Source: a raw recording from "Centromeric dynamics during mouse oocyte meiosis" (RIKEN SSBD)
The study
The dataset holds confocal time-lapses of mouse oocytes in meiosis, on SUMO, PIAS ligases, Sgo2 and PP2A at centromeres, and on centromeric cohesion.

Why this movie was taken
It is one of a set on tagged SUMO2 or SUMO3, in a conjugatable (gg) form, which can be attached to target proteins, or a non-conjugatable (ga) form, which serves as a comparison. This oocyte expresses SUMO2 gg, going by the folder name. Green is tagged SUMO2 (tag not named); magenta is not named, probably H2B-mCherry on chromosomes. Centromeres have no marker of their own. Single panel, a maximum projection of 10 confocal planes 2.7 µm apart, so depth is lost and objects at different heights can overlap. 0.085 µm per pixel, 30 µm field. 112 frames about 6.62 min apart, 0 to 734.4 min; time zero is the start of recording and the stage there is not recorded. It is one of two recordings in the session, probably consecutive parts. Five frames are missing (black). Whole-field jumps are probably re-centring. Smoothed, gamma 0.8, fixed contrast per channel; bleaching uncorrected. No treatment is stated. Nobody chose this recording for what it shows.

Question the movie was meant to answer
Where is conjugatable SUMO2 relative to the chromosomes during oocyte meiosis, and does this change with time?

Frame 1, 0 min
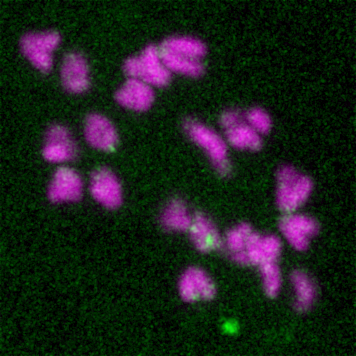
This is a mouse oocyte in meiosis I, where the 20 homologous pairs (bivalents) are held together by crossovers and by cohesin along the sister arms. A spindle without centrioles must orient these pairs; separase then cleaves arm cohesin, while Sgo2 and PP2A protect cohesin at the centromeres until meiosis II. SUMO2 is a small protein that E3 ligases such as PIAS attach to targets, altering their binding and localisation. The tagged gg form can be conjugated, so the movie asks where it gathers around chromosomes as they align and divide, though free SUMO2 contributes to the signal too.

The oocyte is probably in early to mid prometaphase I: its chromatin (probably H2B) is condensed into roughly 20 compact, separate or touching bodies, consistent with bivalents, and SUMO2 marks no nuclear compartment, which suggests the envelope has already broken down. The bivalents lie loosely around a chromosome-poor centre, perhaps the forming spindle, and have not congressed to a plate. SUMO2 lies faintly over nearly all bivalents, at about twice the level of the cytoplasm beside them, as expected if some of it is attached to chromatin proteins, and it is brighter at some chromosome ends or contacts, possibly centromeric. One bright focus overlies a bivalent, although the projection cannot prove contact, and another lies free in the cytoplasm, so not all concentrated SUMO2 is on chromosomes.

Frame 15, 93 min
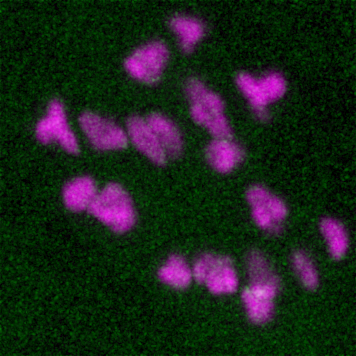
The oocyte remains in prometaphase I: over 93 min its bivalents keep changing neighbours around a chromosome-poor centre without forming a plate. They move independently, since pairs and chains join and separate, so drift of the whole group cannot explain the rearrangement. The forming spindle is probably pushing and pulling them before stable bi-orientation. One bivalent, or a chain of overlapping ones, looks arched and stretched at 33 to 79 min, perhaps under such forces, but the three-lobed and V-shaped bodies may simply be bivalents seen from different angles.

The main change is in SUMO2. Its faint coat over the bivalents loses about half its excess over the cytoplasm by 33 min and roughly two thirds by 73 min, and the foci disappear from most bivalents after 60 min. One bivalent keeps a patch, still distinct at 86 min and fainter now. The cytoplasmic haze does not dim, so bleaching alone is an unlikely cause. SUMO proteases may be removing it, or the assemblies may be dispersing. The free cytoplasmic focus is cut by the field edge at 53 min, so it probably left the view rather than dissolving.

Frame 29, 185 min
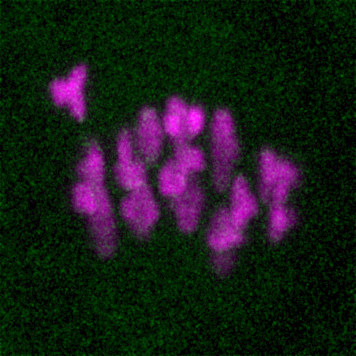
The oocyte is moving from scattered prometaphase toward bi-orientation: its bivalents close the chromosome-poor centre, mostly between 106 and 139 min, then settle into a broad band. The group shrinks from about 26 µm across to roughly 19 by 15 µm, and many bivalents lengthen with their long axes nearly parallel. This is what opposing poles would produce by pulling homologous kinetochores apart while crossovers and arm cohesin resist, so the unlabelled spindle axis probably runs along them. They are still staggered along that axis, so this is not yet a tight metaphase plate.

One three-lobed bivalent is left behind as the others gather, and from 106 min it stays well apart without aligning or stretching like them. It probably lacks proper two-pole attachment, though it could simply be delayed.

SUMO2 does not return as the bivalents come under tension: a faint spot on one bivalent is last seen at 106 min, and afterward it is diffuse, with no clear centromeric or spindle enrichment.

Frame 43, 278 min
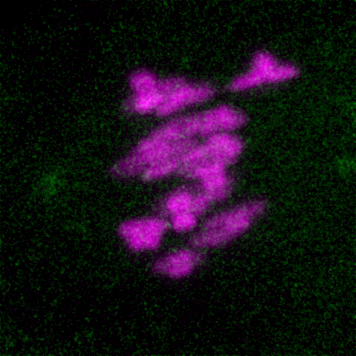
The oocyte remains in late prometaphase I, with its bivalents under tension as the whole spindle appears to turn. The parallel bivalents swing together by roughly 60°, mostly after 198 min, keeping a common orientation. That points to rotation of the spindle or of the entire oocyte, which this view cannot separate. Many bivalents are long and tapered but show no homologue separation, so arm cohesion evidently still holds.

The lagging bivalent stays at the edge, but it approaches an elongated neighbour at 245 to 265 min and is now drawn out toward the group, perhaps gaining attachments. A second, compact bivalent sits off the band at 265 min and lies closer by 278 min, so alignment is still incomplete.

SUMO2 reappears away from chromatin: a faint patch from 218 min moves round with the bivalents, and from about 238 to 245 min a second lies opposite, first about 23 and now 25 µm away. Their positions flanking the bivalents suggest spindle poles, though no pole marker confirms this. The cytoplasmic haze beside the bivalents falls by nearly half from 185 min while H2B stays steady, perhaps through bleaching, turnover or a change in depth. SUMO2 still shows no clear centromeric enrichment.

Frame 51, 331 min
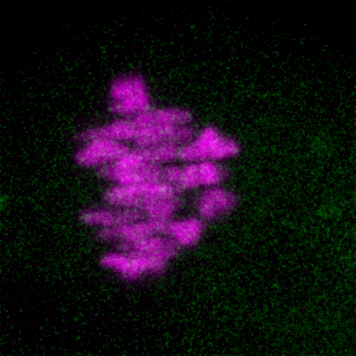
The oocyte is drawing its last outlying bivalent into the array, moving from scattered late prometaphase toward metaphase I. The three-lobed laggard is still apart at 284 min, meets the others around 298 to 311 min and by 324 min lies within the array, tapering toward it. It has probably gained attachments that pull it toward the equator, though it stays on one poleward side. Gaps between the others close as well, but the group remains about 14 µm deep along its axis. Several compact bivalents persist along that same side, perhaps incompletely stretched or tilted to the view, so this is still not a tight plate.

The bivalents turn together by another 20° or so, mostly by 311 min, and no homologues separate.

The SUMO2 patches keep flanking the array along the bivalents' axis, about 27 µm apart at 311 min, which strengthens the spindle-pole reading. They are faint and intermittent, now barely visible, and SUMO2 still shows no clear centromeric enrichment.

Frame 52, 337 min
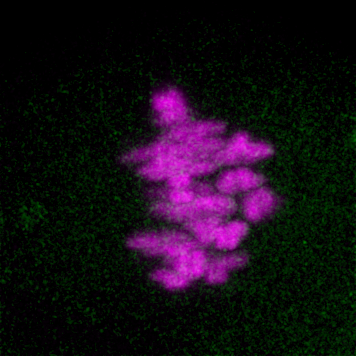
The oocyte is still in late prometaphase to early metaphase I: its bivalents stay bi-oriented as a group without tightening into a plate or separating homologues. The array remains about 13 µm deep along the presumed spindle axis, so no clear further congression occurs in these 7 min. The compact bivalents persist on the same poleward side, and another at one end of the array now stands out toward that side. It may have shifted along the spindle or simply emerged from overlap. Such small adjustments fit kinetochore pulling that is not yet balanced.

SUMO2 supports the spindle-pole reading again. A faint, diffuse patch is clearer on one side, with a weak one opposite, about 28 µm apart and roughly in line with the elongated bivalents. Bivalents and patches shift together by about 3 µm, probably through re-centring or drift, so this is not evidence of spindle migration. SUMO2 still marks no clear centromeric foci.

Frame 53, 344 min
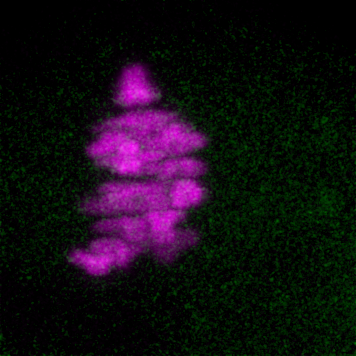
The oocyte makes modest progress toward metaphase I as kinetochore forces bring several staggered bivalents closer to the spindle equator. Most of the array narrows along the presumed spindle axis, from about 13 to 11 µm. A compact bivalent that stood out on one poleward side is now nearly level with its neighbours, and the end bivalent noted at 337 min lies closer to the midline, though still separated from the rest by a gap. Clearer gaps between parallel bivalents also suggest a more ordered arrangement, although a small tilt would change their overlap too. At the opposite end one bivalent now projects poleward, so the pulling is still not balanced, and no homologues separate.

The whole array also shifts by about 4 to 5 µm, probably through re-centring or drift. SUMO2 shows only a very faint patch on one flank; the opposite pole may now lie outside the field, so its absence says little. SUMO2 still forms no clear centromeric foci.

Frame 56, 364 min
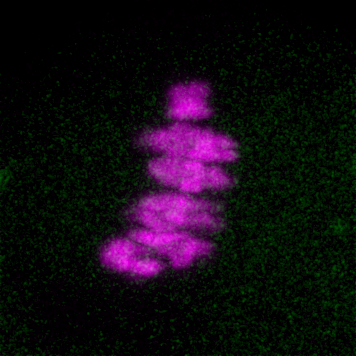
The oocyte now looks close to metaphase I, as its kinetochore-microtubule forces gather the staggered bivalents into a plate-like band. Most bivalents now lie within about 8 to 9 µm along the presumed spindle axis, down from 11 µm, and the compact ones that sat toward either pole no longer stand out there. The isolated end bivalent has come nearly level with the band's midline and looks squarer, perhaps through reorientation or a changed viewing angle. At the opposite end, one or two bivalents still project poleward, so alignment is incomplete. The images between were lost, so the pace over these 20 min is unknown. No homologues separate, and arm cohesion evidently holds.

The bivalents also tilt together by roughly 15°. Two faint SUMO2 patches flank them along the new axis, about 28 µm apart, with the band roughly midway. This strengthens the spindle-pole reading and suggests the pole missing at 344 min lay outside the field. SUMO2 still shows no clear centromeric foci.

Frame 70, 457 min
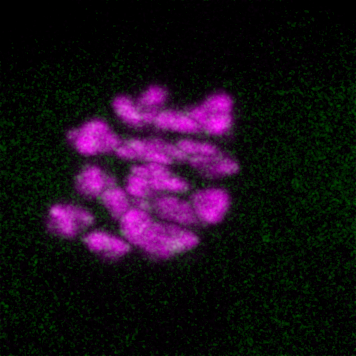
The oocyte loses its metaphase-like alignment instead of entering a clean anaphase I. The plate holds at 377 min, but by 384 min one compact body has left its end toward a pole, and by 417 to 423 min many more are spread on both sides. The array stays about 13 to 16 µm deep along the axis through 457 min, and no two homologue masses form.

Many bodies are now short and rounded, mixed with tapered ones still lying roughly along the axis. Some bivalents have probably lost tension through failing attachments, or some homologues have come apart early as arm cohesion or crossovers give way; overlap prevents a count that would decide. A plate tilting toward the viewer would also broaden, but SUMO2 patches still flank it about 26 to 28 µm apart at 390 to 397 min, just after the first body departs, so tilt is unlikely to explain everything.

One patch persists to 443 min, then only faint haze lies opposite. SUMO2 over the bivalents rises by about a quarter from 377 to 457 min while the cytoplasm beside them does not, a modest return to chromatin before any division, still without clear centromeric foci. The alignment at 364 min was therefore transient.

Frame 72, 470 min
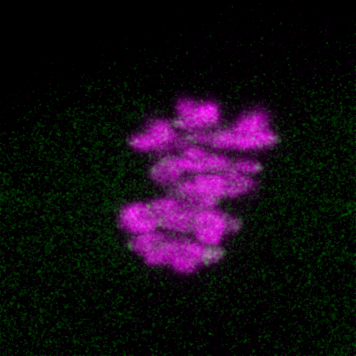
The oocyte is regaining part of its metaphase I alignment: bodies that had spread toward one pole now lie closer to the equator. The array shortens along the presumed spindle axis from about 16 to 13 µm, its middle to about 9 µm, and many bivalents are again elongated and parallel. Kinetochore attachments are probably being corrected and tension restored. Several bodies at one end still project toward both poles, so no tight plate exists. The rapid regrouping makes early homologue separation, which I raised at 457 min, less likely than reversible misalignment of intact bivalents, although univalents could also congress and a change in tilt may contribute.

SUMO2 now overlaps several bivalent tips as faint patches, clearest at one end of the array and hinted at in 457 min. Mouse centromeres sit near chromosome ends and should face the poles in bi-oriented bivalents, so this is possibly weak centromeric SUMO2. Without a centromere marker, and with other tips unmarked, it remains tentative.

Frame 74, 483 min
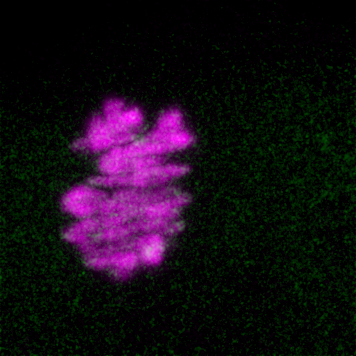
The oocyte continues to restore its metaphase I alignment, as bivalents at one end of the array, which had projected toward both poles, are drawn back toward the equator. That end shortens along the presumed spindle axis from about 13 to 10 µm, mostly by 476 min, and long parallel bivalents now pack side by side. The recovery is partial: the opposite half stays about 10 to 11 µm deep, and a rounded body still sits on its poleward edge, perhaps without balanced tension. No homologues separate.

The bivalents also tilt together by roughly 15°, so spindle or oocyte rotation may explain some of the tighter packing; the 5 µm shift of the array is probably re-centring or drift.

SUMO2 again overlaps several tapered tips and one compact body, but these patches are weak at 476 min, so centromeric enrichment remains tentative. A very faint patch about 17 µm from the midline, roughly along the bivalents' axis, may mark one pole; the other would lie outside the field.

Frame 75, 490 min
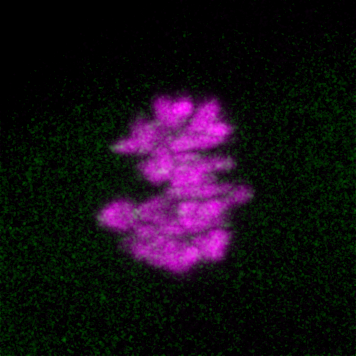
The oocyte's realignment stalls: its bivalents are still pulled along a common axis, but kinetochore forces have not balanced them at the equator. After discounting a shared shift of about 3 µm (probably re-centring or drift), most bodies in the half of the array with the rounded body move 1 to 2 µm toward the opposite pole. The rounded body does not follow, so it now stands out with only a thin, faint link to its neighbour, and one tapered tip projects further on the other side. The array deepens from about 11 to 13 µm. The rounded body probably lacks balanced two-pole tension; it could be a univalent or an intact bivalent seen end-on, and slight rotation may add to the stagger. No homologue masses separate.

SUMO2 fades from the compact body it marked at 483 min, while faint patches overlap one tapered tip, another body and the thin link. This inconsistency weakens the case for stable centromeric enrichment. No polar patch is clear.

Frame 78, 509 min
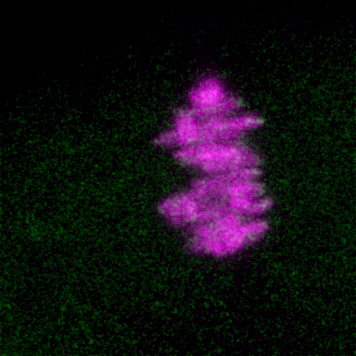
The oocyte resumes congression: its kinetochores probably regain more balanced pulling, drawing the staggered bivalents back toward a metaphase I band. The array shortens along the presumed spindle axis from about 13 to 10 µm, mostly by 496 min, while staying about 15 µm wide. The outlying rounded body rejoins its neighbours by 496 min and then tapers toward its pole, as expected if it is gaining two-pole tension. That makes an intact, previously unbalanced bivalent more likely than a univalent, though a change in tilt could also alter its shape. Several tips still project, and no homologue masses separate.

SUMO2 now lies over the bivalents as a whole, at about three times the level of the cytoplasm beside them, and is brighter at tips facing both poles, including the rounded body's, most widely at 503 and 509 min. Because mouse centromeres lie near chromosome ends, this revives the case for weak centromeric SUMO2 that I thought weakened at 490 min, but on top of a broader chromatin signal. Individual patches still vary, and no centromere marker confirms it. A very faint haze about 15 µm to one side may mark a pole.

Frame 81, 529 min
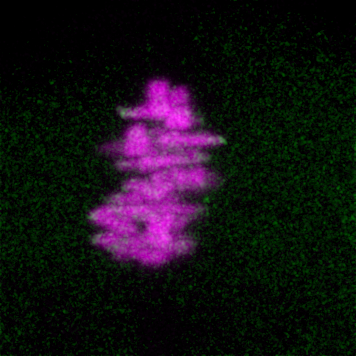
The oocyte keeps its bivalents under two-pole tension but makes no net progress toward a tight plate. The array deepens from about 10 to 11 µm along the presumed spindle axis by 516 min and stays there, as bodies in one half sit nearer one pole. The formerly rounded body, which had tapered at 509 min, becomes compact again at 516 min and nearly spherical at 523 min; at 529 min tapered bivalents occupy its place. It has probably lost and regained tension or turned relative to the view, so the two-pole attachment I inferred at 509 min was not stable. The bivalents also rock together by 10 to 20° and back. No homologue masses separate.

SUMO2 stays over the bivalents generally and continues to be brightest at several tips facing both poles, most sharply on thin, stretched ends at 529 min. Its recurrence there strengthens the centromeric reading, still without a marker. Small SUMO2 foci also lie off the chromosomes, at different positions in successive images, so they may not be one structure.

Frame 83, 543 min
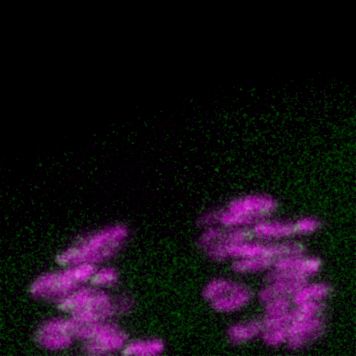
The oocyte enters anaphase I: separase has probably been activated and cleaved arm cohesin, releasing the crossovers and letting spindle forces pull homologues to opposite poles. At 536 min the staggered bivalents still form one array about 11 to 12 µm deep; one image later, two masses lie roughly 16 µm apart centre to centre, with a chromatin-poor gap of about 6 µm at its widest. They part along the bivalents' previous axis, confirming it as the spindle axis. This first visible mass separation makes widespread homologue separation at 457 min unlikely.

The oocyte never formed a tight plate at the end. Mouse oocyte checkpoints are known to tolerate some misalignment. A rounded body now trails on the inner side of one mass and an elongated one on that of the other, so some chromosomes may be lagging; the masses meet the field edge, preventing a count.

SUMO2 remains weak, overlapping several poleward tips, which fits leading centromeres, plus a few internal sites. The gap shows no clear midzone enrichment.

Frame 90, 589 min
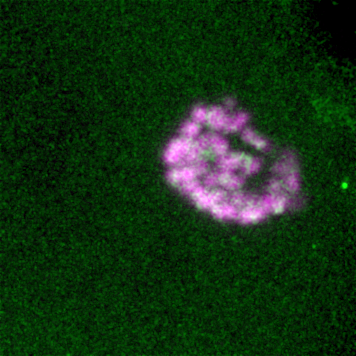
The oocyte completes the visible part of anaphase I and probably enters telophase I: spindle elongation carries the homologue masses from about 16 to 20 µm apart by 549 min and at least 23 µm by 556 min. One mass then leaves the field; the one followed from 569 min, probably the set staying in the egg, still has an elongated chromosome projecting from it. By 576 min this chromosome has largely joined the mass, so it was probably late rather than lost. The chromosomes then pack into a curved, ring-like mass about 11 µm across, losing their separate outlines. The rounded trailer in the other mass still lags at 549 min, and its fate is unseen, as is polar body extrusion.

SUMO2 now changes most clearly: over the chromatin it climbs to between two and three times its 549 min level, forming a broad coat with brighter patches that is no longer confined to tips. The cytoplasm beside the chromosomes brightens by a similar factor, while H2B brightens only by about a quarter. Chromatin therefore holds SUMO2 at about three times its surroundings, but its share barely grows. More tagged SUMO2 or a better imaging position could raise both signals, so this is not clear evidence of new conjugation as Cdk1 activity falls. A bright free focus appears at 589 min.

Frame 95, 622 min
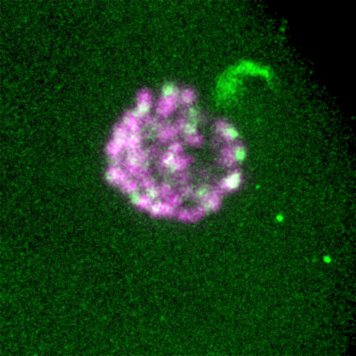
The egg's chromosome set is probably passing from telophase I toward prometaphase II. Oocytes normally skip interphase here, and these chromosomes stay condensed: the packed mass rounds into an open shell about 12 µm across, with separate rods again standing out at its rim. No smooth nucleus forms.

SUMO2 redistributes in two places. On chromatin, the broad coat gives way in part to compact patches, emerging from about 602 to 609 min and sharpest now on outward chromosome ends. About 17 or 18 can be told apart by 609 to 622 min, close to one for each of the 20 chromosomes expected. Mouse centromeres lie near chromosome ends, so SUMO2 may be concentrating at pericentromeres, where cohesin must persist until anaphase II; no centromere marker confirms this.

Away from chromatin, a SUMO2 crescent, faint at 589 min, becomes prominent from 595 min between the chromosomes and the cell edge. It lies 9 to 10 µm from the set's centre, roughly on the side where the other set left, so it is probably a midzone or midbody remnant from the first division. A spindle pole remains possible, no polar body is visible, and fixed mouse oocytes showed SUMO-2/3 only on chromosomes in anaphase I (PMC11496499). Its changing brightness and outline may partly reflect movement through the imaged depth.

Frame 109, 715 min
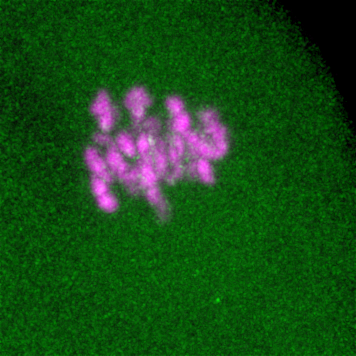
The egg progresses through prometaphase II and now looks close to metaphase II. The chromosome shell loosens by 635 min and breaks open at 642 to 655 min into scattered rods and bent bodies, probably dyads, as a new spindle presumably captures them. By 681 min many lie parallel, suggesting two-pole tension, and by 701 min they gather into a band. One body stands well apart from 688 to 701 min; at 715 min it has either rejoined or left the imaged volume. The array is still about 11 to 12 µm deep, not a tight plate, and shows no anaphase II.

SUMO2 is most sharply focal on chromosomes at 635 min, when about 20 patches can be told apart. About 15 remain at 655 min and 10 at 668 min, with only a few traces by 675 to 688 min. Meanwhile the cytoplasm brightens by over a third, so bleaching cannot explain the loss; deconjugation or dispersal probably does. It echoes early prometaphase I. At 655 min one patch sits near a bent body's bend, which would fit joined centromeres. The SUMO2 crescent is already gone from view by 629 min, perhaps disassembled or out of depth.

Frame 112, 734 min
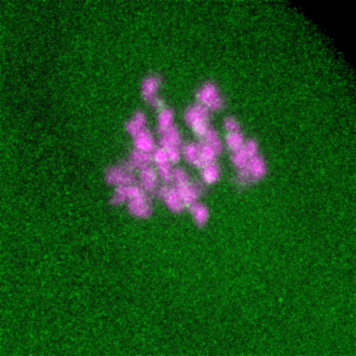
The egg remains in late prometaphase II as the recording ends: its probable dyads are pulled along a common axis, but not held at one equator. Gaps open by 721 min, and by 728 min several long rods lie parallel in a band about 10 to 11 µm deep. By 734 min the array has deepened to about 13 µm, with small bodies projecting toward both poles. Kinetochore attachments are probably still being corrected, though tilt may add to the stagger. No sister masses separate, so "close to metaphase II" at 715 min was premature.

SUMO2 stays weak, in small patches mostly inside the array. The clearest lies at the base of one projecting body at 728 min, then on a thin link joining it to its neighbour at 734 min. If these are the stretched sisters of one dyad, SUMO2 would mark their joined centromeres, where protected cohesin should still hold. Two overlapping dyads could look the same, and without a centromere marker this stays tentative.

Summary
A mouse oocyte separates homologous chromosomes and then, without interphase, builds a second spindle that holds sister chromatids until fertilization. Here, scattered bivalents in prometaphase I (0 to 93 min) gathered between about 106 and 139 min and stretched along a common axis, as two-pole pulling against crossovers and arm cohesion would produce. One laggard joined at 298 to 324 min. A plate-like band formed at 364 to 377 min, began to loosen at 384 min, was widely spread by 417 to 457 min and partly recovered from 470 min, so attachments were probably being corrected repeatedly. Anaphase I became visible between 536 and 543 min, presumably after separase cleaved arm cohesin. Homologue masses were at least 23 µm apart by 556 min. The set that was followed packed by 589 min, reopened without forming a smooth nucleus, scattered by 655 min and aligned partly by 701 to 734 min, ending in prometaphase II. Polar body extrusion and sister separation were not seen.

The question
The movie answers this partly: SUMO2 on chromosomes changes with stage. A faint coat with foci covers the bivalents at 0 min and largely fades by 73 min, though one bivalent keeps a patch to about 106 min. Chromosomal signal returns slowly from about 400 min, brightest at poleward tips (470 to 543 min). A broad coat is strong after anaphase I (569 to 589 min) and resolves into some 17 to 20 patches (609 to 642 min), which fade to traces by 675 to 688 min. Off chromatin, faint patches flank the bivalents, probably at spindle poles (218 to 443 min, intermittently). In a non-conjugatable SUMO3 oocyte of the same set that divided, chromosomes stay near or below the cytoplasm and show no such patches, which suggests the enrichment needs conjugation. That is one oocyte with a different SUMO, however. Tip positions suggest centromeres, but there is no centromere marker, and projection hides depth.

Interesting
1. After anaphase I SUMO2 becomes focal, with nearly one patch per chromosome. I am sure of this, less sure that they are pericentromeres. The earlier overall rise is harder to read: cytoplasm brightens equally, and in another SUMO2 gg oocyte that did not divide during its recording, chromatin and cytoplasm also brighten late. Division is therefore not required. Compare gg with ga of the same SUMO, normalised to H2B in three dimensions, with a centromere marker and a SUMO E1 inhibitor.

2. A SUMO2 crescent lies between the chromosomes and the cell edge, on the side where the other set left, prominent from 595 min and gone from view by 629 min. It may be a midzone or midbody remnant, or a spindle pole. Its presence is clear, its identity is not. Image tubulin, a midbody marker and a pole marker with SUMO2.

3. The plate-like alignment was lost, and anaphase I began from a staggered array with probable trailing chromosomes. This could reflect unstable attachments and a tolerant checkpoint, or light or expression stress. The misalignment is fairly certain, although tilt contributes. Track kinetochores and Mad2 in SUMO2 gg, ga and uninjected oocytes at low light, then count chromosomes in the eggs.

